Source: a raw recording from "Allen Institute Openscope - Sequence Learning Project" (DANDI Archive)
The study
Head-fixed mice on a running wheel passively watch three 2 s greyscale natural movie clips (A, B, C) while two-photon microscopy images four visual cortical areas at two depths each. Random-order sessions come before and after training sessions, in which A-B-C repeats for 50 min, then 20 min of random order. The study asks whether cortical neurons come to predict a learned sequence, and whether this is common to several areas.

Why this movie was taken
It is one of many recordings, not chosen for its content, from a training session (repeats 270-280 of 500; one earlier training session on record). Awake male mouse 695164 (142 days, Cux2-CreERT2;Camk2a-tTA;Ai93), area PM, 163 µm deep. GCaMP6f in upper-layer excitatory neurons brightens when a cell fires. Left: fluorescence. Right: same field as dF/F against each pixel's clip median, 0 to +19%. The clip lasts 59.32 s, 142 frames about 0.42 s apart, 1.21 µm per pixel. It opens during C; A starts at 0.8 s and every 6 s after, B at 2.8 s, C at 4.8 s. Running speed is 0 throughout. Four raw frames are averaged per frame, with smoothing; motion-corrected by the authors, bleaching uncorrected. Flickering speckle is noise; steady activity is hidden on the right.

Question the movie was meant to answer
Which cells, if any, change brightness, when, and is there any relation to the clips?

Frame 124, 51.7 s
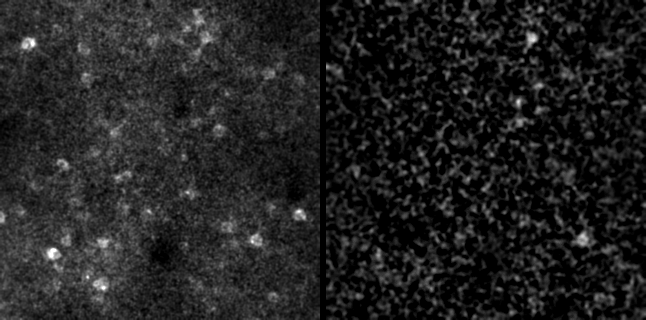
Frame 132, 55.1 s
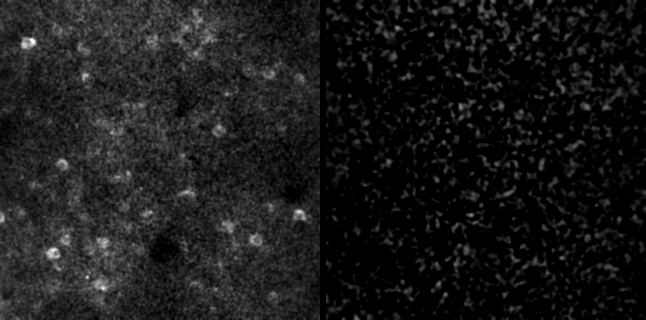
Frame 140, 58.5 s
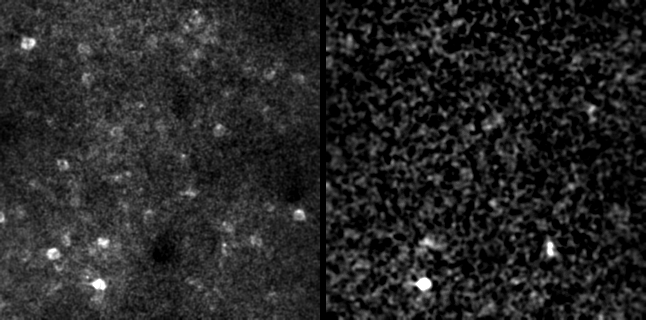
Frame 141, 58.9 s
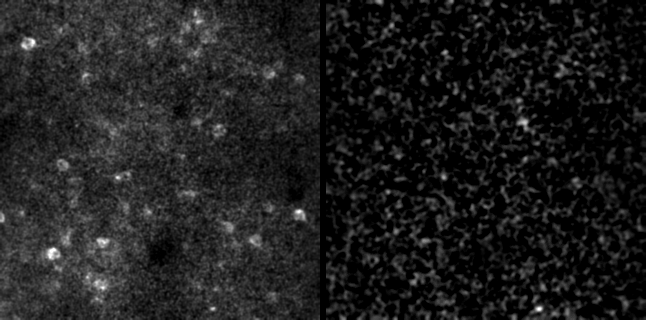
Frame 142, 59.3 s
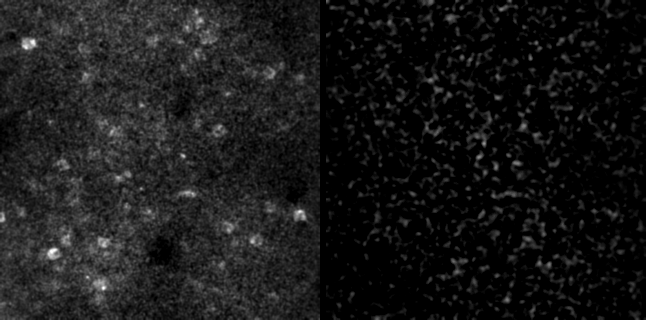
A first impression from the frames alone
A neuron that bursts once here, late in B, is reported the next day to fire after the onset of A. The soma exceeds the display range at 58.5 s, 1.7 s into B, and is near baseline one frame later. This is its only clear burst of the minute. The summary, not these frames, reports that in a clip of the same field the next day it fired within 0.8 s of A onset in nine of ten cycles, and after about half of the A clips in random order the day after. If the match across days is right, a nearly silent cell gained a reliable clip response between training days. Representational drift, a small depth difference between days, or a response state that this minute missed could each explain it without learning.

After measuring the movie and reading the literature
Neuron ignores clip one day, answers it next
In one filmed minute a mouse visual-cortex neuron fired after none of 10 showings of a film clip, and in a minute the next day after 9 of 10; four other neurons with clear clip timing on that next day also lacked it in the first minute, and nothing here ties the change to learning.

What cannot be tested comes first: no pre-training movie, no other minute of day 142 and no eye data are available, so the cause of the change is open.

The observation holds. On day 142 the lower-left soma fires one clear burst, at 58.48 s, late in B (+20%, 9.4 MAD), and is at baseline 0.42 s later. The event matches the next day's event image (r=0.79) and is not a flash (+1.8% globally). It is the same cell: field and cell shifts agree, and its resting patch with two bright puncta correlates at 0.98 and 0.96 with the later days. After A it exceeds 3 MAD in 0 of 10 clips on day 142, 9 of 10 on day 143, and 5 of 10 on day 144 in random order, with 0 of 19 other stimuli. The counts do not depend on neuropil correction or window length. Next-day responses added to the day-142 trace are recovered in 9 of 10.

The interpretation, a nearly silent cell gaining a clip response between training days, is only partly supported. First, the cell is not alone: five ROIs are strongly locked on day 143, none on day 142, and injected day-143 profiles would have been detected in all five. A field-wide difference is only suggestive without the target: 1 v 7 of 103 ROIs at p<=0.005 (p=0.065), 9 v 15 at 0.05 (p=0.28). Against a general lapse, transients were as frequent (67 v 65), and the target changed most of 104. Second, on day 144 it answered 4 of 4 A before 20 s and 1 of 6 later (unplanned, p=0.048), so silent stretches occur in a responsive cell. Third, main is a somewhat different plane (whole-field correlation 0.81 and 0.73 v 0.92), though this cell is well preserved. Fourth, it was selected for its contrast, and one minute of a long session was sampled.

A after grey or A can drive it, so this is not evidence of sequence prediction. State, gain or drift is my inference.

The record reports no cells and no paper was found. The nearest result opened is PMC8397766: in V1, movie-response peaks emerge and vanish between sessions, sometimes suddenly. PMC8397750 adds fixed episodes of varying gain, and PMC9481246 a contribution of behavioural state. What is left is one PM example over one day. Registering day 142's other minutes and the pre-training session would decide it.

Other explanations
(a) Depth or plane difference, about 8% as main cause for this cell. For: nominal 163 v 157/159 um; whole-field image correlation 0.81 and 0.73 between main and the later days, 0.92 between the later days; one other locked ROI (92) has a poor patch match, r=0.75. Against, for this cell: patch r=0.98 (4 of 100 higher) and a 9 MAD event in main.
(b) Learning-related gain of the A response between training days, about 8%. For: response present on both later days, absent before. Against: no pre-training movie, no other minutes of day 142; clip A had been shown about 270 times that day and in an earlier session; one selected cell.
(c) Prediction of A from C, about 2%. Against: in random order it answered A after grey (2/2 above 3 MAD), A (2/3), C (1/3) and B (0/2); C is not required, and firing follows A onset. Small counts, confounded with time.
(d) Registration error, about 1%: puncta, shape, process and shifts agree.
(e) Noise or flash at frame 140, about 2%: global rise 1.8%; event soma-shaped with its process.
Unlisted causes make up the rest.

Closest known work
NEAREST: PMC8397766 (Marks & Goard 2021; passages opened). V1, GCaMP6s, natural movies. Same: single-neuron movie-response peaks emerge and disappear independently between sessions, in some cases suddenly; drift also occurs without viewing in the interim; pupil size correlates moderately with response gain (r=0.31), although the authors conclude arousal does not explain differential stability. Differs: V1 not PM, weeks not one day. Left as new here: one PM cell over one day, with A-selectivity kept in random order.
PMC8397750 (Xia et al. 2021; passages opened): movie-locked spiking episodes keep their timing while gain varies over weeks. Same kind; V1, weeks.
PMC9481246 (Sadeh & Clopath 2022; passages opened): behavioural state contributes to apparent drift of movie responses. Population level, Neuropixels.
PMC10849505 (passages opened): passive sequence training in V1 L2/3 over days; not shown to match this cell.
PMC10684504, PMC7237886, PMC10192216, PMC11499870: search results only, not opened.

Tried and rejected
Flash or lateral motion at frame 140: does not account for the event. Wrong cell: rejected. Neuropil coefficient and window length: 0/10, 9/10 and 5/10 unchanged at 0, 0.7 and 1 and at 0.85, 1.2 and 2.0 s. Low sensitivity (injection): rejected for this cell. My first wording that the field as a whole was poorly locked: narrowed to suggestive after a check. Sham cycle length: 0-1 locked ROIs (24 use the method; sham in 24). Bleaching: first and last ten-frame means differ by under 0.5% in all three movies. Processing: averaging four raw frames and smoothing blur burst timing to about 0.4 s and could hide single spikes, and clipping lowers peaks, but neither can turn 9/10 into 0/10, since an event of this cell is visible in main. Excerpting can: 59 s of a session over an hour long may by chance be an unresponsive minute. dF/F scales differ between movies, so raw units and MADs were used as well.

